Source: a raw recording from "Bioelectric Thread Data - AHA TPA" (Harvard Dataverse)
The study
The authors make bioelectric threads, fibrin threads seeded with human iPSC-derived cardiomyocytes (WTC-GCaMP6f line), meant to carry excitation between pieces of heart tissue. The protocol uses Matrigel-coated threads and adds 5% human cardiac fibroblasts. Fabrication conditions such as cell purity are varied.

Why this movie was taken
It is one of several microscope recordings documenting threads in culture on different days after seeding, with purified or unpurified cardiomyocytes. This one is a thread with unpurified cardiomyocytes, day 3 after seeding. It is a single brightfield view converted to grey, so no dye or calcium signal is shown and cell types cannot be told apart. No stimulation is recorded; whether a contraction blocker was used is not recorded. It was filmed through a microscope with a consumer camera at 29.97 frames/s: 286 frames, 33.4 ms apart, 0-9.51 s, the whole recording. Frames were shrunk from 1920x1080, with one fixed contrast and gamma 0.7. Micrometres per pixel are unknown and magnification differs between movies. Shifts of the whole field may be stage or camera shake.

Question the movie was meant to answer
What does the seeded thread look like at day 3, how is cell material distributed along it, and does any part of it move during the recording, and if so where and when?

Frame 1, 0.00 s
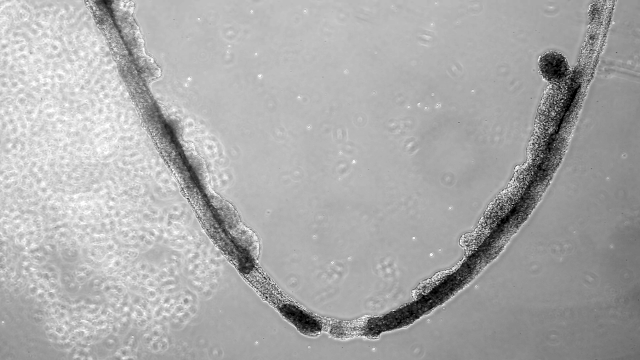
Human iPSC-derived cardiomyocytes, with about 5% cardiac fibroblasts in the protocol, are building a strand of heart tissue on a Matrigel-coated fibrin thread. In a working strand, cardiomyocytes couple through gap junctions, so an action potential passes from cell to cell; each one lets in calcium, and the sarcomeres shorten and tug on the compliant fibrin. Fibroblasts lay down and remodel matrix. The thread can only carry excitation if coupled muscle is continuous along it, and because this batch is unpurified, non-muscle cells from the differentiation probably occupy some of its length. The recording asks whether the tissue moves, and whether any motion is shared or local.

At day 3 the cells have attached but cover the thread unevenly. They form thick, light-blocking tissue along much of one arm, with lobed sheets on its inner side and a compact rounded aggregate attached near its upper end. At the bend, dense segments are separated by paler stretches with little tissue, possible weak points for conduction. The other arm carries thinner lobes along a dense streak, which could be packed cells or a fold in the thread. Out-of-focus cells beneath it probably missed the thread and settled on the dish. One frame cannot show beating, and brightfield cannot identify the muscle cells.

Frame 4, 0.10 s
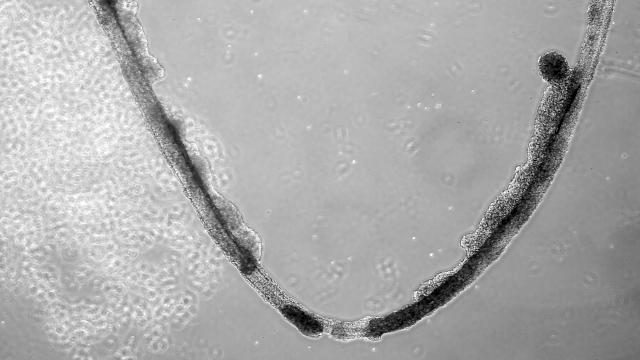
The thread itself is moving, and its cardiomyocytes are the likeliest cause. Over about 0.1 s the thinner-coated arm swings sideways toward the inside of the loop by about a sixth of the thread's width, carrying its lobed tissue along almost unchanged in shape. The bend follows by about half as much and sinks a little, while the rounded aggregate and upper end of the thickly coated arm barely move. The out-of-focus cells on the dish stay put, so this is not stage or camera shake.

The thread is already moving fast as the recording opens, and two phases of a beat could look like this. Calcium-activated sarcomeres could be shortening and pulling on the compliant fibrin, or muscle that was already contracted could be relaxing and letting stretched fibrin recoil. These first frames cannot tell which. The arm that moves most need not hold the active muscle: no segment clearly shortens or thickens, so it may be towed by tissue elsewhere, including outside the view. Medium flow nudging a loose thread is also possible. Repeated out-and-back movement would strengthen the case for beating. Shared motion does not show electrical coupling across the pale gaps, because the fibrin can transmit force passively.

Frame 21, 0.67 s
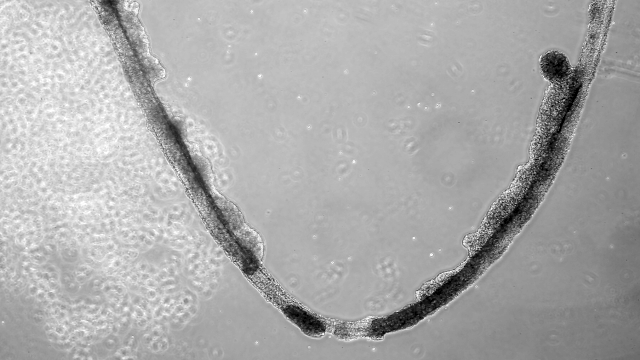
The thread keeps moving the same way but slows down, as it would if tension were being released. The thinner-coated arm finishes most of its remaining inward shift by about 0.4 s and then hardly moves. The bend follows it sideways, and the thickly coated arm and its rounded aggregate shift outward and then climb slowly along the arm, away from the bend. Cells on the dish keep their places, so the thread itself is shifting.

A fast start that fades without a reversal fits relaxation better than a new pull. In other iPSC-cardiomyocyte tissues a twitch often rises within a few tenths of a second, then relaxes as calcium is pumped back into stores and out of the cell. Probably the muscle was already contracted when recording began, and the strained fibrin is now recoiling against the medium. A loose thread settling after a disturbance would slow down in much the same way. The dense segments and the pale gap between them keep nearly the same length, so no local shortening shows. Only a repeated out-and-back cycle would separate these readings.

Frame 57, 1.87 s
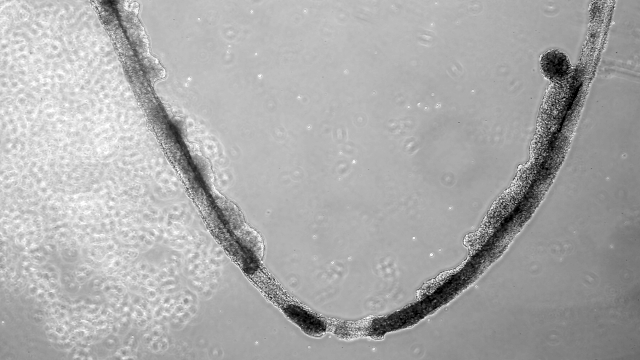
The thread has almost come to rest, and no part of it beats during these 1.2 s. The thinner-coated arm hardly moves. The thickly coated arm and its rounded aggregate still creep upward, away from the bend, by about a twentieth of the thread's width, and the bend drifts toward that arm by about half as much; both have nearly stopped by 1.87 s. Neither a twitch nor local shortening shows anywhere along the visible thread.

The motion so far was therefore quick at first, then slowed and faded without reversing. If the cardiomyocytes were contracted when recording began, this is the slow end of relaxation, as the last tension and the last stretch of the fibrin are lost. A loose thread settling after a disturbance would look much the same. If it was relaxation, the next beat should pull the thread quickly back toward its starting position. The quiet spell does not rule that out: human stem-cell-derived cardiomyocytes in fibrin-based heart tissue fired spontaneously at only 0.08 to 0.7 Hz (PMC3197640).

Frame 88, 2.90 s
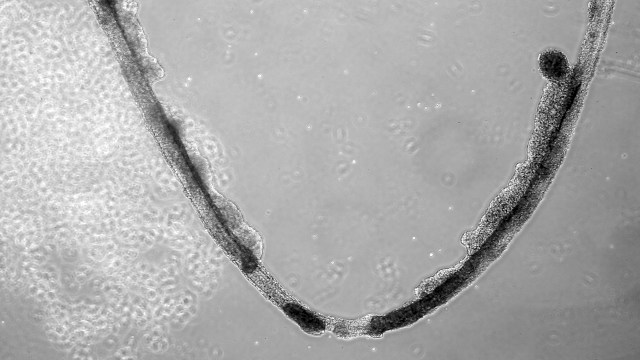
The thread has begun moving back toward its starting position, as expected if the opening swing was relaxation and a new beat is now starting. It stays at rest until about 2.75 s. From about 2.8 s the rounded aggregate and thickly coated arm edge inward; the thinner-coated arm follows about two frames later and shifts outward by 2.90 s, and the bend lifts by nearly as much. Cells on the dish do not move, so the thread itself is being displaced.

An abrupt reversal after a quiet spell is harder to explain by passive settling, so a beat is now the better reading, though a pulse of medium flow remains possible. Probably an action potential has released calcium in coupled cardiomyocytes, and their sarcomeres are tightening the thread. The aggregate's small lead could mean that the pull starts on or beyond the thickly coated arm, or only that slack fibrin passes tension along late. The dense segments at the bend keep nearly the same spacing across the pale gap. No segment clearly shortens, so the site of contraction is unknown.

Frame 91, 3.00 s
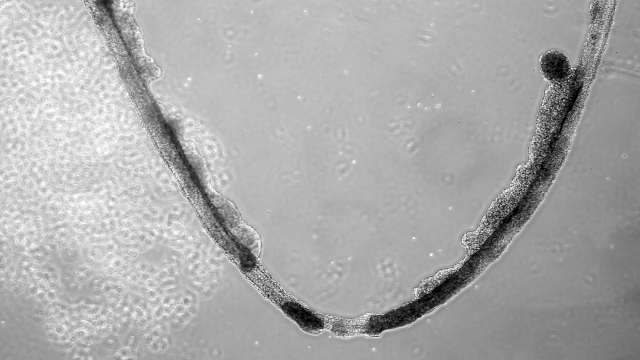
The pull on the thread continues and is now spreading its two arms apart. The thinner-coated arm keeps moving outward frame by frame, carrying its lobes without obvious change in shape, and it moves furthest near where it leaves the view. The bend rises further, by a few percent of the thread's width, and shifts toward that arm. The rounded aggregate, which had moved inward at the start of this pull, gives up almost all of that shift and also slides down toward the bend. Cells on the dish stay still.

The arms are thus no longer drifting the same way, which a uniform push by the medium would not readily produce. Contraction that peaks at different times along the thread would fit, as would a compliant loop flexing and rebounding after one pull, perhaps from muscle outside the view. The aggregate's shift is small beside that of the thinner-coated arm, and one instance cannot show that it belongs to a beat.

The dense segments bordering the pale gap come closer by at most about half a percent, which slight tilting could also produce, so the contracting site remains unidentified.

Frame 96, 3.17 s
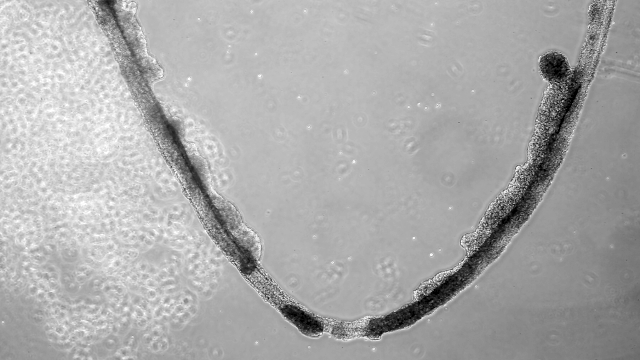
The pull has passed its peak and the thread is relaxing. Just after 3.0 s the thinner-coated arm stops moving outward, by about three tenths of the thread's width from rest. From about 3.07 s it slips back inward in large steps, and by 3.17 s more than half of its excursion is undone, while the bend sinks almost fully. The rounded aggregate and the middle of the thickly coated arm edge inward, so the loop is narrowing and deepening, undoing the earlier spread. Cells on the dish stay still.

The thread was drawn one way for about 0.3 s and is now going back nearly as fast, so a beat is better supported. Probably calcium is being pumped back into stores and out of the cardiomyocytes, cross-bridges are detaching, and the stretched fibrin is recoiling. Elastic rebound after a single tug would look similar, and the return is not yet complete.

The dense segments at the bend keep their length and spacing as they descend, so they appear to be carried rather than visibly shortening. The site of contraction remains unknown.

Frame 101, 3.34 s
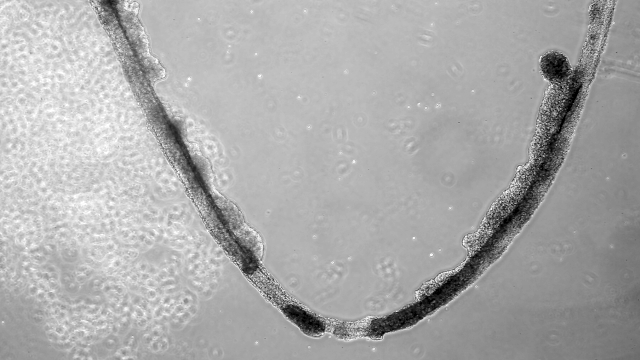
The thread is still relaxing, and its return now resembles the slow creep seen after the opening swing. The thinner-coated arm continues inward in small steps, the bend shifts the same way with little further sinking, and the thickly coated arm and its rounded aggregate have turned outward. The aggregate's inward move at the start of the return was therefore brief. Cells on the dish stay in place.

This resemblance strengthens the view that the recording opened during a relaxation and that the pull near 2.8 s was a second beat. Probably, as cardiomyocytes clear calcium and their tension falls, the stretched fibrin carries the thread back against drag from the medium, which would make the return gradual. A loose thread recovering from a repeated outside push could follow the same path.

The dense segments keep their spacing across the pale gap and the lobes keep their shape, so the tissue here is still being carried, with the contracting site unidentified.

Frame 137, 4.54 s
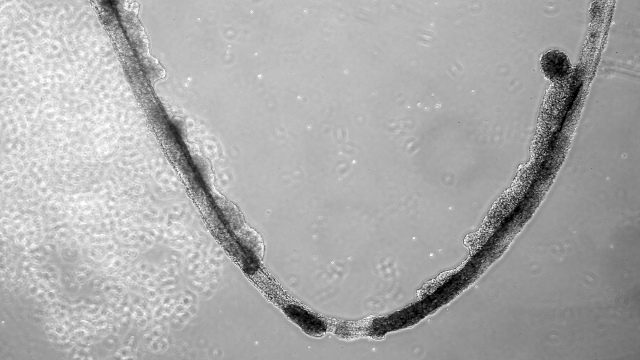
The thread is finishing its return and settling into a second quiet phase, with no new beat during these 1.2 s. The thinner-coated arm is almost still. The bend creeps toward the thickly coated arm by nearly a tenth of the thread's width, and that arm and its rounded aggregate creep upward and outward; most of this is over by about 4.1 s, with only traces after. The creep carries the bend slightly past where it lay in the first quiet phase. The lobes and dense segments keep their shape and spacing, and cells on the dish stay in place.

The sequence of quick pull, fast early return, slow creep and rest now matches the part of the cycle seen after recording began. This supports spontaneous beating. Probably the cardiomyocytes have cleared most of their calcium, and the last creep is stretched fibrin and tissue recoiling slowly against the medium.

If the opening swing followed a beat that peaked near 0 s, and the next peaked near 3.0 s, a regular rhythm would bring another pull shortly before 6 s. A disturbance from outside would have no reason to keep that timing.

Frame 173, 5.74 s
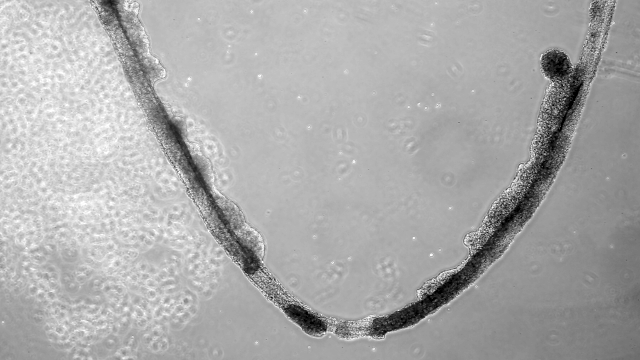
The thread stays close to rest throughout these 1.2 s, with no clear new beat by 5.74 s. The thinner-coated arm holds its position. The bend and the thickly coated arm with its rounded aggregate still creep outward and upward, by only about a hundredth of the thread's width, and lie slightly beyond their place in the first quiet phase. The lobes and dense segments keep their shape and spacing. Elastic recoil is probably almost complete, and tension in the cardiomyocytes is low and steady.

This stillness does not yet count against a regular rhythm. The last pull began between 2.7 and 2.8 s and peaked near 3.0 s. Because the opening peak could have come slightly before recording began, the interval is about 3 s or a little longer, so the next pull is due at around 5.8 s or soon after. A pause this long, if the beat is spontaneous, would probably reflect slow pacemaker depolarisation in whichever cells set the rhythm, which brightfield cannot show. A single outside disturbance would also leave the thread quiet, so the next half second is the real test.

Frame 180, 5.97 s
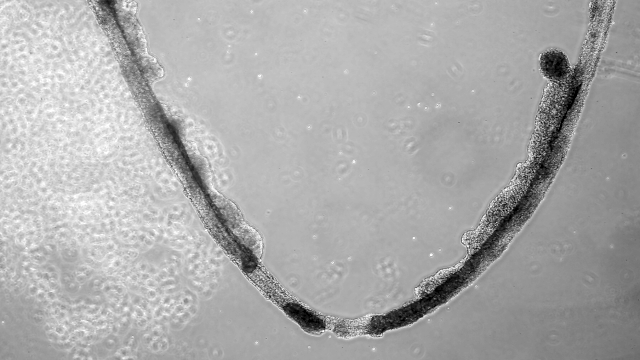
A new pull has begun, when a regular rhythm predicted it, so spontaneous beating is now clearly the best reading. The rounded aggregate edges inward first, from about 5.85 s. The thinner-coated arm barely moves until about 5.91 s, then shifts outward, and by 5.97 s the bend has lifted nearly as far. The order and directions are those of the pull that began near 2.8 s, about 3.1 s earlier, and cells on the dish again stay still.

An isolated outside disturbance would be unlikely to return on time and take the same path. Probably a pacemaking group of cells has fired again, releasing calcium in coupled cardiomyocytes so that their sarcomeres tighten the thread. The aggregate led by about two frames in both pulls, which hints that the pull starts on or beyond the thickly coated arm, but slack fibrin passing tension along could cause the same delay without electrical conduction. The dense segments still show no clear shortening.

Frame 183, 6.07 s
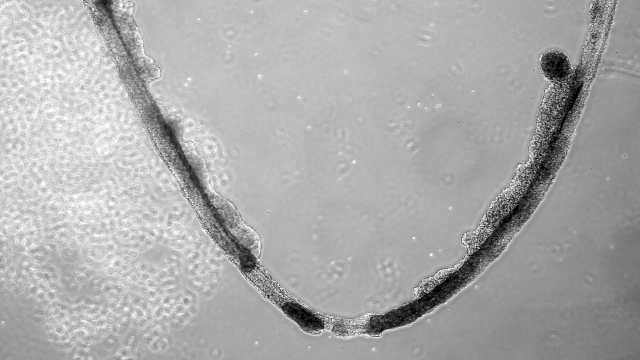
The thread is reaching the peak of this beat, and its two arms spread apart just as they did near 3.0 s. The thinner-coated arm moves outward in large steps right up to 6.07 s, with its lobes unchanged in shape. The bend lifts until about 6.04 s and then starts to sink while still shifting toward that arm, and the rounded aggregate reverses its early inward move and edges back outward. Cells on the dish stay still.

The aggregate's reversal also came in the last beat; its repetition makes it a real part of the cycle. Probably the cardiomyocytes are close to peak force, with the rise in calcium ending and the stretched fibrin increasingly resisting further shortening. The opposed motion, and a bend that peaks just before the arm, could mean that muscle along the thread peaks at different times, or that a compliant loop flexes the same way after each tug; the second needs no conduction along this stretch. The dense segments at the bend keep their spacing to within about half a percent, so the contracting site remains unidentified.

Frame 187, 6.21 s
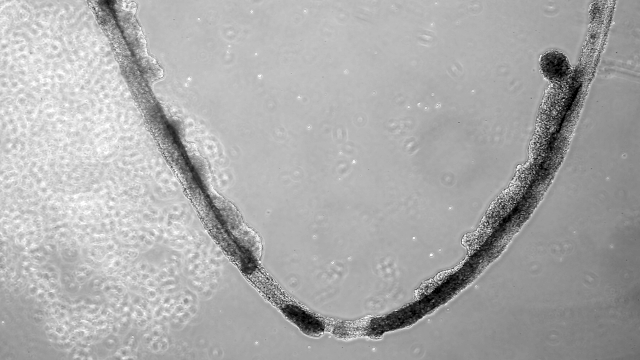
The beat has peaked and the thread is relaxing again, retracing the return that followed 3.0 s. The thinner-coated arm stops moving outward at about 6.07 s, then slips back inward in steps that grow towards 6.21 s. The bend sinks, and the rounded aggregate edges slightly inward, so the loop narrows and deepens as before, while cells on the dish stay still.

The pull and the start of its return now repeat about 3.1 s apart. Counting back, a peak would fall just before recording began, which fits the opening swing as early relaxation. Probably the cardiomyocytes are taking calcium back into stores and pumping it out, so their force falls and strained fibrin recoils. The growing steps suggest that force fades gradually from its peak, though drag could also delay the recoil.

The lobes and dense segments keep their shape and spacing, so the contracting site remains unidentified. At this rhythm, the next pull should begin near 9.0 s.

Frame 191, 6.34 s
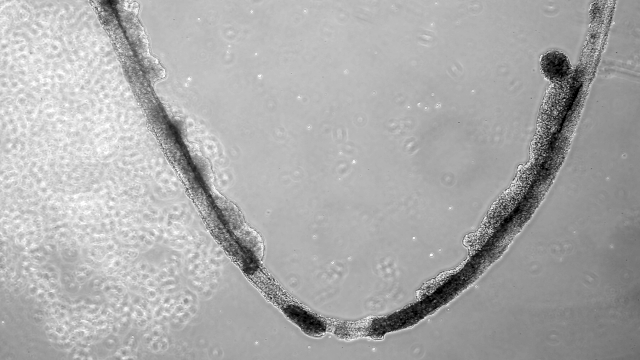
The thread keeps relaxing, and its return is already slowing toward the creep that ended the last beat. The thinner-coated arm slips further inward, mostly by about 6.27 s and then in smaller steps, carrying its lobes unchanged. The bend shifts the same way with little more sinking. The thickly coated arm and rounded aggregate now edge outward, so the aggregate's inward move was again brief. Cells on the dish stay still.

The same turn came about 3.1 s earlier, so the return path repeats as well as the pull. Probably much of the cardiomyocytes' active force has already gone as calcium is cleared, leaving strained fibrin and tissue to recoil against the medium's drag. Slowing as the stored strain runs out would fit that, although a gradual fade of the last muscle tension would look alike. The dense segments keep their spacing across the pale gap, so the tissue here is still seen only being carried.

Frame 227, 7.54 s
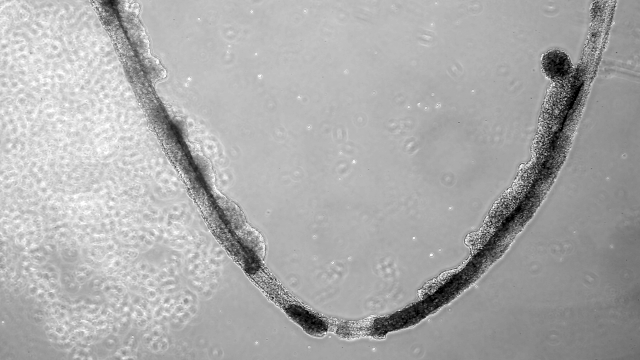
The thread finishes its return and enters a third quiet phase, with no new beat in these 1.2 s. The thinner-coated arm creeps slightly further inward, while the bend moves toward the thickly coated arm by nearly a tenth of the thread's width, and that arm and its rounded aggregate edge outward and upward. About three quarters of this is over by about 6.9 s, and the rest fades slowly. Lobes and dense segments keep their shape and spacing, and cells on the dish stay put.

The same creep followed the peak near 3.0 s, so the whole cycle has now repeated, including its slow tail. The creep again runs past the previous resting place, so the loop does not settle in exactly the same position each time. Probably the cardiomyocytes have cleared most of their calcium and the fibrin is giving back its stored strain; slow yielding of the fibrin or slack drawn in from outside the view could add the extra shift. Fast movement fills only about a quarter of each cycle; the long pause would fit slow depolarisation in the pacing cells, which brightfield cannot show. No extra twitch appears in any tissue segment, so no second, independent rhythm is visible, though weak contractions could go unseen. A pull near 9.0 s remains the prediction.

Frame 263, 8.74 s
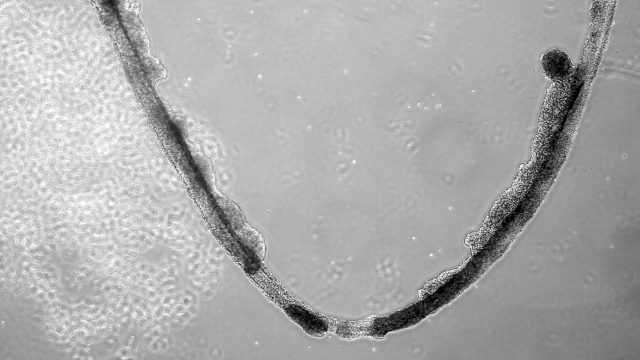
The thread stays close to rest for these 1.2 s, and no part of it beats. The lobes of the thinner-coated arm and the dense segments at the bend keep their shape and spacing. The rounded aggregate and thickly coated arm creep upward by a last trace until about 8.6 s, then begin to ease back down.

The pause is what a rhythm of about 3.1 s predicts, since the next pull is due near 9.0 s. The thread has not come back to quite the same place, though: the bend now rests further toward the thickly coated arm than in either earlier quiet phase, by a little under a tenth of the thread's width relative to the first. Cells on the dish have not shifted, so the loop itself is slowly changing its resting shape, perhaps because the fibrin yields or slack is redistributed outside the view; a slow fall in resting muscle tension is also possible. Probably calcium in the cardiomyocytes is near its resting level, so few cross-bridges are pulling, while the pacing cells slowly depolarise toward threshold. Neither the calcium nor the voltage can be seen in brightfield. The absence of small twitches in the thick tissue again gives no sign of a second rhythm.

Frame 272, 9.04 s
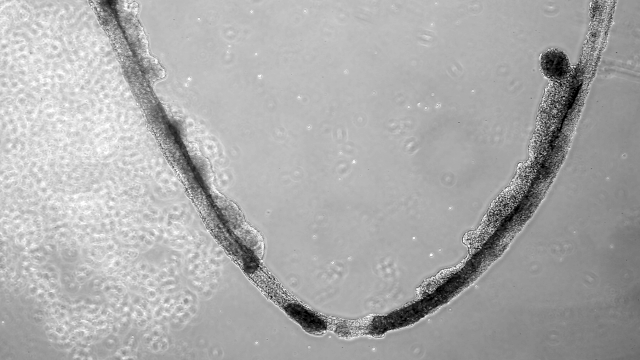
The thread has started its third recorded pull, on the predicted schedule but with a slower lead-in. From about 8.7 s the rounded aggregate and thickly coated arm slide slightly down toward the bend, and the bend drifts toward the thinner-coated arm. The quick phase starts near 8.94 s, when the aggregate and upper thick arm edge inward; the thinner-coated arm shifts outward from about 9.0 s, as the bend lifts. Cells on the dish stay still.

Three pulls about 3.1 s apart, taking nearly the same path, point to a steady rhythm of roughly 19 to 20 beats per minute. Probably the pacing cells have again reached threshold, and calcium released in coupled cardiomyocytes is letting their sarcomeres tighten the thread. The slow lead-in could be early, weak contraction in tissue outside the view, or slack shifting along the loop.

The aggregate's small lead also appears for the third time, favouring a pull that starts on or beyond the thickly coated arm, though fibrin taking up slack could still produce it. The segments bordering the pale gap keep their spacing to within about half a percent, and no segment clearly shortens.

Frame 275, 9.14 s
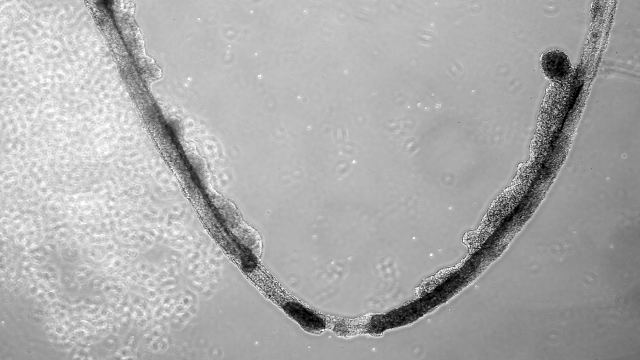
The thread is nearing the peak of its third recorded beat, and its arms spread apart just as they did near 3.0 s and 6.07 s. The thinner-coated arm moves outward in large, nearly even steps through 9.14 s, its lobes carried almost unchanged in shape. The bend rises further and shifts toward that arm, while the rounded aggregate gives up its early inward move and edges back outward. Cells on the dish stay still.

Each phase, and not just the onset, now recurs about 3.1 s apart. Probably one pacing source drives the same muscle each time, and calcium-activated sarcomeres are close to peak force against the increasingly strained fibrin. That regularity still does not show conduction along this stretch, because a compliant loop would flex the same way after each remote tug.

The dense segments bordering the pale gap approach each other by only about half a percent, as in the earlier beats, and slight tilting could account for that. The contracting site remains unidentified. Relaxation should begin almost at once.

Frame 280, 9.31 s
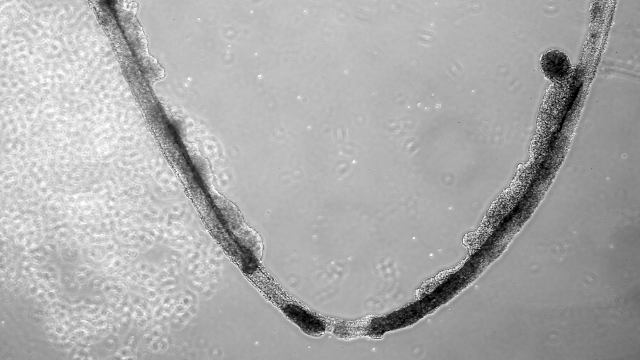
The third beat has peaked and the thread is relaxing, as the two earlier cycles predicted. The thinner-coated arm hovers near its outermost position until about 9.2 s. It then slips inward and down, mostly in the last few steps, carrying its lobes unchanged. The bend sinks with it and the rounded aggregate edges very slightly inward, so the loop narrows and deepens again, while cells on the dish stay still.

The pull again gives way to the return within about 0.3 s of starting, so the active phase keeps its duration as well as its timing. Probably each action potential releases a similar pulse of calcium, and its removal lets cross-bridges detach and the strained fibrin recoil. The brief hover would fit force fading gradually from its peak, though drag from the medium could also delay the recoil.

The dense segments at the bend keep their spacing, so the visible tissue is still seen being carried, and the contracting site remains unidentified.

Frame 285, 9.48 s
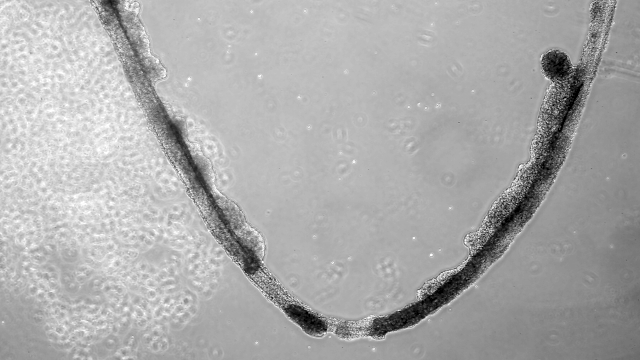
The thread is still relaxing from its third recorded beat, and the return is slowing toward creep as it did near 3.34 s and 6.34 s. The thinner-coated arm slips further inward, mostly by about 9.38 s and then in smaller steps, carrying its lobes unchanged. The bend shifts the same way with little more sinking, and the thickly coated arm edges outward, its rounded aggregate following by less. Cells on the dish stay still.

Probably calcium clearance has removed most of the cardiomyocytes' active force, and strained fibrin is recoiling against the medium's drag. The recording ends before the rest phase returns.

By day 3, then, the unevenly coated thread is moved by a steady, most likely spontaneous beat about every 3.1 s. The dense segments again keep nearly the same spacing, so which tissue contracts, and whether excitation crosses the pale gaps, would need calcium imaging of the GCaMP6f signal along the thread.

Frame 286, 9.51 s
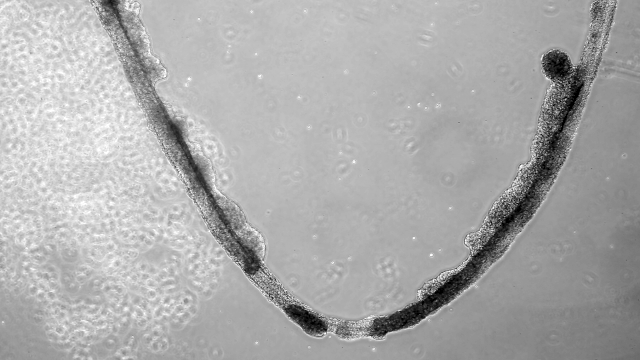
The thread slips only a trace further along its return in this last 0.03 s, by a few hundredths of its width at most. The thickly coated arm, its rounded aggregate, the dense segments at the bend and the lobes of the thinner-coated arm all shift the same way and keep their shape. A step this short says little, but it fits a thread whose fast recoil is over, with cardiomyocyte tension probably low and the strained fibrin giving back the last of its stretch.

The recording stops before this third return is complete, so the final rest is not seen. The regular rhythm therefore rests on three recorded pulls, or two full intervals of about 3.1 s, plus an opening swing that fits the relaxation of an earlier beat.

